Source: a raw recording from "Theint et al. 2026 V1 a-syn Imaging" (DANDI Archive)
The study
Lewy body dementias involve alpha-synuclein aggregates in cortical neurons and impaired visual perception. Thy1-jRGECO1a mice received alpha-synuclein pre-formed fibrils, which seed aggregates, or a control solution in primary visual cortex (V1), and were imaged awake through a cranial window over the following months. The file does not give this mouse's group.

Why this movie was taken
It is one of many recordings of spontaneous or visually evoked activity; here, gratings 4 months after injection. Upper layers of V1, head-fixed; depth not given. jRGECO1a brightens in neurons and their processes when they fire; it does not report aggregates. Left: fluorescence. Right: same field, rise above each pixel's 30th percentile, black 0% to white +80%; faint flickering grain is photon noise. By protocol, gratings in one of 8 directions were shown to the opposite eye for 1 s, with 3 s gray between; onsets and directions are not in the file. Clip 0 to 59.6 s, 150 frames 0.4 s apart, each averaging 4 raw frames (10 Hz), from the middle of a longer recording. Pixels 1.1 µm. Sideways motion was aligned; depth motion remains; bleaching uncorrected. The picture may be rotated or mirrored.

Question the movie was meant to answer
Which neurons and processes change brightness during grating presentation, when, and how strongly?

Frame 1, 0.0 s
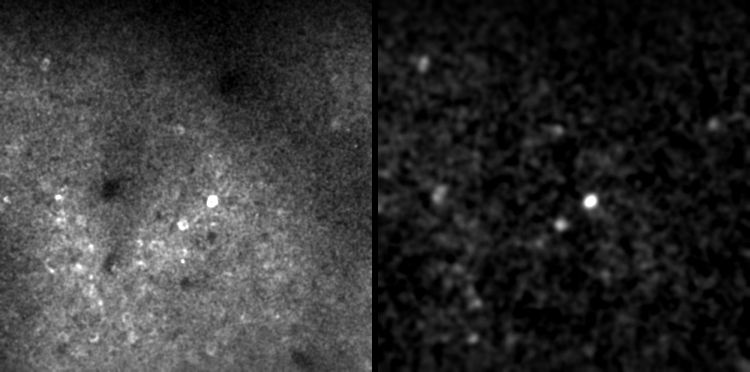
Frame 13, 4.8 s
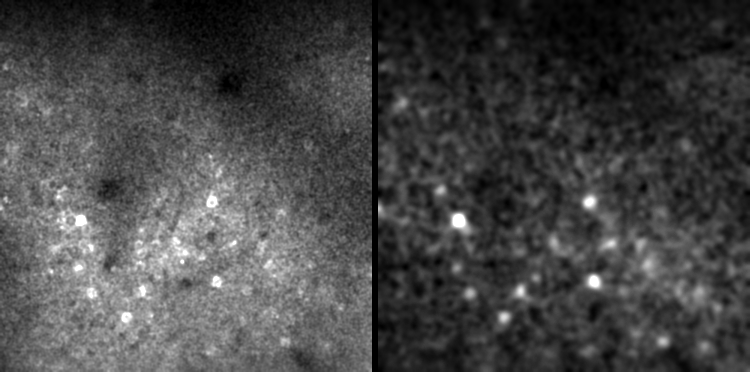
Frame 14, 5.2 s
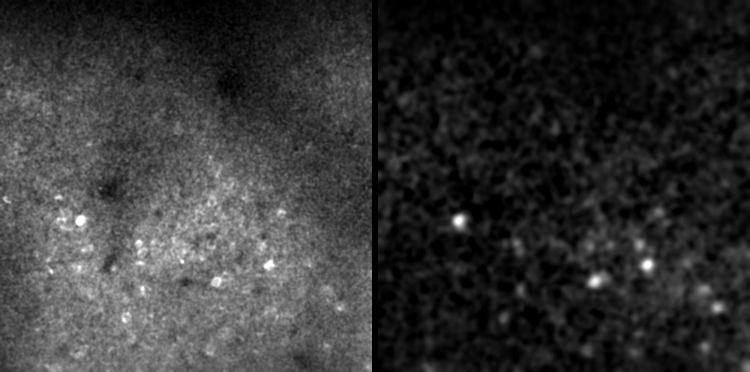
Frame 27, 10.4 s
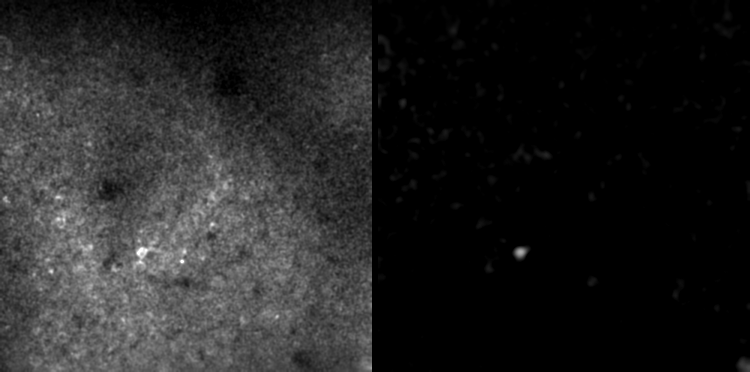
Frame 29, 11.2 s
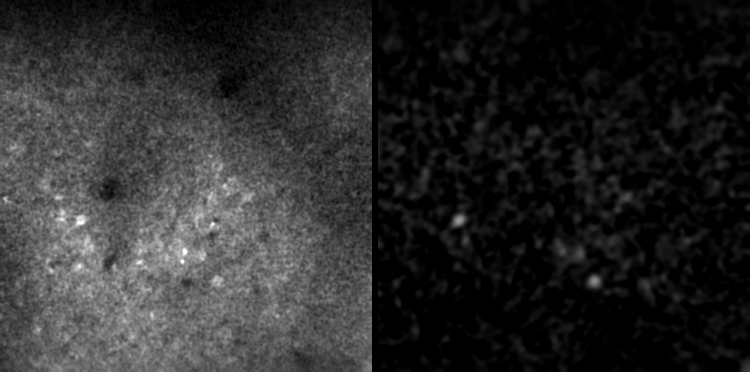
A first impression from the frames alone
A minority of cells keep a preferred point in the 4 s cycle, and groups prefer different points. Seen: the upper-right neuron rises at 13.6, 21.6, 33.6, 53.6 and 58.0 s, all within 0.4 s of one cycle phase. The soma near the upper vessel is raised at 30.4, 34.0 and 54.0-54.4 s, also a narrow phase range and close to that of the upper-right cell. Earlier analysis in the summary found about a quarter of active cells with 4 s modulation, central-left cells peaking at a different phase. Known: V1 cells may respond to grating onset, sustained presence or offset. Inference: these two cells may share an onset or offset response missing in the loudest bursters, so the most visible cells may not be the most visual.

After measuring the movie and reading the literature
A few visual neurons follow the 4-second stimulus
In one mouse's visual cortex, one neuron brightens at nearly the same moment of the 4-second grating cycle in all 7 of its large events, and 48 of 248 active spots show a weaker timing preference, which is what a minority of visually driven cells would give.

What could not be tested comes first. Grating onsets, directions, injection group and the rest of the recording are unavailable, so onset against offset responses, tuning and any effect of synuclein remain open. Two added claims failed: central-left cells share no phase (3 of 16 locked), and the most visible cells are not less visual (8 of the 20 largest locked, 40 of 228 others).

What stands is a real visual rhythm in a minority of cells. The upper-right neuron puts 7 of 7 large transients at 1.6 or 2.0 s of the 4 s cycle, and a 4 s period explains 45% of its variance against at most 6.5% elsewhere. It alone passes the strictest correction. The cell near the upper vessel peaks 4 times, each at 2.0-2.4 s, in 4 of 15 cycles; it passes a 10% false-discovery limit with five others. A cell tuned to some directions would do this, but that is inference.

In the population, 48 of 248 cells are locked where 12 are expected. Spots without cells are not silent, with 27 of 300 locked, so background light and neuropil contribute; the excess in cells remains (Fisher p = 0.0007), also without the two named cells. The same test finds 71 of 268 cells in mouse 627, no excess in mouse 329 (13 of 183), and none in three black-screen movies, two of them from this mouse. Focus follows the cycle slightly in mouse 627 but not here.

Locked cells fall into two opposite groups, 23 and 20, one rising when the other dips. The split reappears in cycles not used for sorting. But non-cell spots split alike, 13 and 11, so suppressed cells are a possibility and not a finding.

A brief rise each cycle, present even in the darkest pixels, looks like stimulus light reaching the detector. In mouse 329 it repeats with a fitted period of 4.004 s. It is too small to make the named cells' transients, and 42 of 248 cells stay locked after its removal. The upper-right neuron rises in the same frame, which favours an onset response if the pulse marks onset; its lag to the driven group differs between mice, so this clock is only suggestive.

Averaging four raw frames limits timing to 0.4 s but cannot create the rhythm, as identically treated black-screen clips lack it. The source could not be opened. In the nearest paper I opened, 52% of Thy1-jRGECO1a cells respond to gratings. The finding is ordinary: correctly noticed visual responses, over-read in two respects.

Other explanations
(a) Chance timing of spontaneous bursts: rejected for the upper-right neuron and the population; not for most single cells at p of 0.01-0.05, since about 12 of the 48 are expected by chance.

(b) Neuropil left over or over-subtracted: real. 27 of 300 non-cell spots are locked and split into the same two phases, so part of the 48 and much of group B may be this. For group B as a whole: about 0.4. It cannot make the 20-90% transients of the named cells.

(c) Stimulus light in the detector: real, under 4 raw units of about 130. It inflates uncorrected counts (49% locked without subtraction) but 42 of 248 stay locked after its removal. As the whole cause: about 0.03. At single-frame level the pulse is noisy here: only 2 peaks pass 4 sigma, and none in mouse 627.

(d) Depth motion in step with the stimulus: focus measure flat here, but NOT flat in mouse 627 (template correlation 0.863 to 0.843, sem 0.003), so that repeat is less clean. About 0.05 here.

(e) Offset rather than onset response: open, about 0.3.

(f) Group B as suppression by gratings, or as an off/rebound rise in gray: both open.

(g) An effect of alpha-synuclein: untestable.

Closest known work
Nearest: PMC6181368 (opened at passages). Thy1-jRGECO1a mice, V1 layer 2/3, gratings in 8 directions: 52% of cells responsive (ANOVA p<0.01), some tuned. Same indicator, area and type of stimulus. Different: anesthetized, stimulus times known, and cells defined by an increase during the stimulus. Left as new here: nothing in kind; only the recovery of the 4 s cycle without stimulus times, a method point.

PMC7092962 (opened at passages): about half of superficial layer 2/3 neurons respond to gratings. Agrees that many upper-layer cells do not; known directions and depths.

PMC4537103 (opened at passages): early and late (rebound) V1 responses to brief flashes in awake mice; different stimulus, bears on the off/rebound rival.

PMC8643497 (opened): cortical activity in a synuclein mouse; my word search returned only references.

PMC7574469 (opened): gave only stimulus methods.

PMC12324519 (source): could not be opened. Suppression by gratings in some V1 cells is established knowledge; I opened no paper that shows it.

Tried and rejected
Not possible: alignment to true onsets, direction tuning and the rest of the recording (clip = 600 of 1500 raw frames). Directions from trial similarity failed: spread of correlations 0.25 in the response window, 0.23 in a control window. Spatial clustering of phase: none. Cell-free spots as a clean null: not clean, 27 of 300 locked. Loudness hiding visual cells: not supported.

Data handling: each movie frame averages 4 raw frames, so 4 s is exactly 10 frames and timing is no finer than 0.4 s. This cannot create the rhythm: identically averaged black-screen clips lack it. No duplicated frames; 0.04% of pixels saturated. Slow trends were removed, so bleaching is not the cause. The 60 s excerpt holds only 15 cycles, which limits single-cell claims. Single-plane imaging leaves depth motion of single cells open. Bright rows at 38.8 and 52.4 s were seen but not pursued.

